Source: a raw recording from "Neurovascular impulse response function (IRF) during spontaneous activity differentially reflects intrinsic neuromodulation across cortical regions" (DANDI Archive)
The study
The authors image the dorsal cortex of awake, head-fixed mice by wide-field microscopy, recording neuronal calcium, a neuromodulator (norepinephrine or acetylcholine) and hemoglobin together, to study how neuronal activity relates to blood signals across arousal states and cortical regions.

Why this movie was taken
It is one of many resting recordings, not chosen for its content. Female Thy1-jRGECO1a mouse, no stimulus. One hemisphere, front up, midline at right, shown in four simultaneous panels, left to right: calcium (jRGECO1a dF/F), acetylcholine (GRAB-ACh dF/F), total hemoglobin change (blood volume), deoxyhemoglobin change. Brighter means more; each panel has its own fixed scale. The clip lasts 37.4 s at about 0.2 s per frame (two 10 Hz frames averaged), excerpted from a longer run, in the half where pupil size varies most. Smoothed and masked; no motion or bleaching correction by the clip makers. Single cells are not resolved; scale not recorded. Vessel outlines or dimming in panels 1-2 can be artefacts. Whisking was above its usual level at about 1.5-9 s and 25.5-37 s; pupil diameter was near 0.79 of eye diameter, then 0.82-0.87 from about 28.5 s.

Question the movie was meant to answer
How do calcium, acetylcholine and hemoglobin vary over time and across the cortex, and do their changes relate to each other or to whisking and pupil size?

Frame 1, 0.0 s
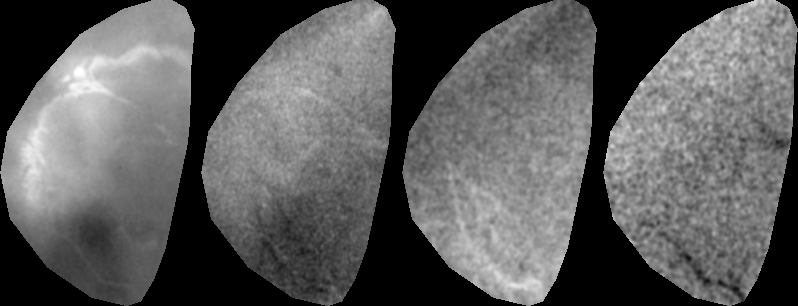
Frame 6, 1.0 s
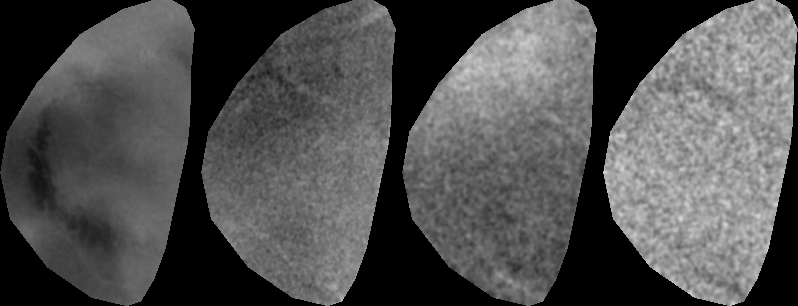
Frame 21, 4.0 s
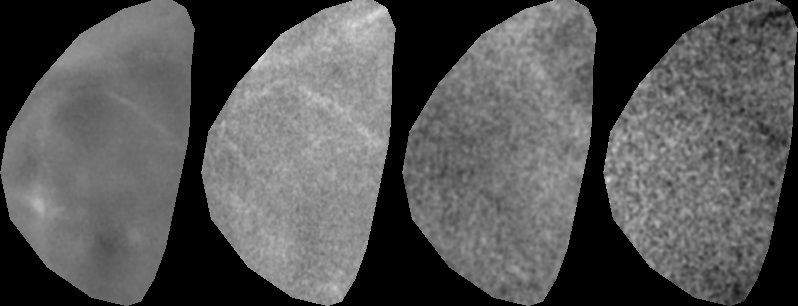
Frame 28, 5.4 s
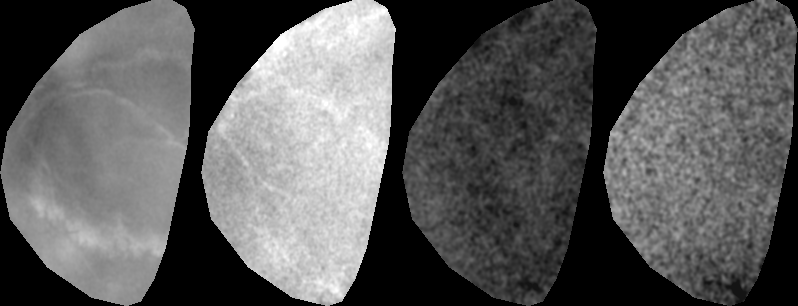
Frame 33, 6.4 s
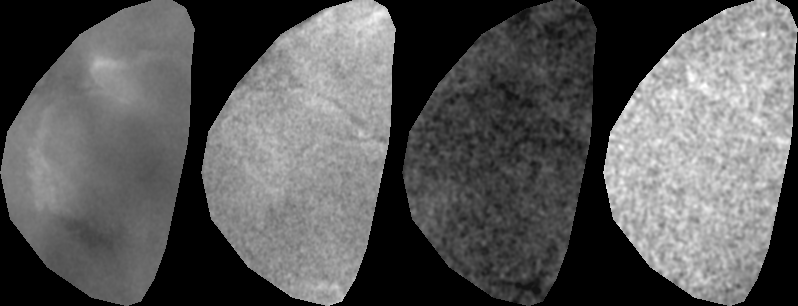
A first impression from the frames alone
A thin, jagged calcium contour stays in place and flips between excess and deficit: cortical border or iso-brightness contour. Seen: one narrow ragged contour is bright at 0.0, 29.8-30.8, 36.2 and 37.0 s and dark at 9.6, 19.2, 22.8, 24.4, 26.0 and 26.6 s, without travelling. The acetylcholine panel shows no matching ring, and only the thin medial end follows a vessel. My notes found it swings with the hemisphere average, only more strongly, and recurs in another clip of this mouse. Inference: a border zone around somatosensory cortex could have unusual gain, expression or connectivity. A less obvious option is an iso-brightness contour of the raw jRGECO1a image, where detector response changes slightly at one light level (some scientific cameras join two gain ranges; the camera here is not stated). Pixels sitting near that level would then exaggerate every shared swing, and the contour would bend along a vessel edge, as the medial end does. If so, part of the 'deep silences' and 'rebound' read along this ring is not neuronal. If not, it is a sharp functional border with amplified excitability.

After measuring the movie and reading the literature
Calcium ring is probably a camera brightness-level artefact
A thin ring that seems to exaggerate brain-wide calcium swings also has extra random pixel noise, bends along blood vessels, and takes other shapes or is missing in other mice, so it is most likely a camera response change at one brightness level and not a band of unusual cortex.

What is not tested comes first: raw brightness counts were unavailable, so it is inferred, not seen, that the ring follows one light level, and the camera of these files is not named.

The ring itself is real in the movie. It brightens and darkens with the hemisphere. Its slope on the surrounding swing is 1.25, against 0.96-0.98 beside it, and acetylcholine and hemoglobin show nothing there.

Is cortex or camera doing the amplifying? Tissue can amplify neuronal signals but not photon noise, which arises at detection. In 4 of 4 clips with such a contour (3 mice), fine pixel noise is raised on it 1.22-1.31 times after shared fluctuations are removed. In three of these the excess fades within 3 pixels, as pixel noise does; in rec_16124008 some correlation remains. A simulated band of truly high gain left pixel noise unchanged. With strong, very fine local activity it could reach 1.21, but only at more than twice the background noise observed.

A response change at one light level also predicts that bright and dark versions lean to opposite sides. On the frontal arc they do in 4 of 4 clips, by 1.1-2.1 pixels. Around the whole ring the shift is marginal, and a frame-by-frame test failed in this clip while passing in its sibling. A step model fits only slightly better than a saturating gain, and sharp steps fit worse, so the transition is broad.

The course of the line also argues against a cortical border. It forks along vessels, differs in layout between mice, and is absent in 2 of 6 clips. Whether those two clips fail to cross the level is unknown.

Could processing have made it? Two-frame averaging and 1-pixel smoothing could not by themselves draw a vessel-following line in one panel. Division by the temporal mean hides the raw brightness landscape and would leave a response change visible only as a contour. Each movie is a 37 s excerpt.

The nearest paper opened, the group's instrument paper, records at 16-bit depth with Andor sCMOS cameras and divides by a temporal mean. It expects uneven brightness not to matter for normalised changes. From general camera knowledge such modes join two gain ranges; that this join is the cause remains inference. The study's own paper was not found.

Consequence for this clip: along the ring, up to about 1.2-1.7% dF/F is probably not neuronal, and 'silences' or 'rebounds' traced there should be discounted. Raw histograms or another illumination power would settle it.

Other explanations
Border zone of unusual cortical gain, expression or connectivity (0.03). For: rings central cortex, repeats in the same mouse (expected for either account), and a saturating gain fits almost as well. Against: the noise excess with noise-like spread, opposite-side displacement, vessel-following course, and different or absent contours in other mice.
Blood-volume or hemoglobin-correction leak (0.03). For: parts follow vessels. Against: no ring in slope or noise of ACh, HbT or HbR in 2 of 2 clips tested, and the sign follows the calcium swing.
Motion across a brightness edge (0.01). For: ruler-straight lines in two mice do show motion-like noise. Against: excess noise stays after 40 coherent components are removed.
Display clipping or clip processing (0.01). Against: clipped pixels excluded; few frames affected.
Within the detector family, a converter or calibration nonlinearity other than a gain join (about 0.2) cannot be separated here.

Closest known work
PMC11177117 (opened, passages): nearest paper. Same group, same indicators and same kind of system; describes uneven brightness and 16-bit sCMOS recording. Differs: no brightness-level contour in dF/F in the passages read. That these very files used that camera is inferred.
PMC9188588 (opened, passages): sCMOS characterisation; says its method does not correct possible camera nonlinearities. Differs: super-resolution, no contour in calcium maps.
PMC13120293 (not opened, abstract): dual-gain CMOS fusion needs calibrated parameters; airborne camera.
Left as new: only the practical warning that a light-level response change can mimic a functional border in wide-field dF/F, with a noise test for it. It was not found in print in the searches made, which were few. That 16-bit modes of such cameras join two gain ranges is general camera knowledge, not taken from a paper read here.

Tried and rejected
A check failed on an import; checks returned nothing and were rerun as 19 and 24. Registration of the two same-mouse clips gave shifts below 1 px and the ring barely moved, so it gave no independent test. The framewise centroid test failed in the main clip. The first best step fit lay at the edge of its grid; a wider grid kept only a small advantage. Raw-intensity overlay, raw histogram gap, atlas overlay and illumination-power tests could not be run. Literature searches 10, 27, 31 and 33 found no published account of this artefact in wide-field calcium imaging.

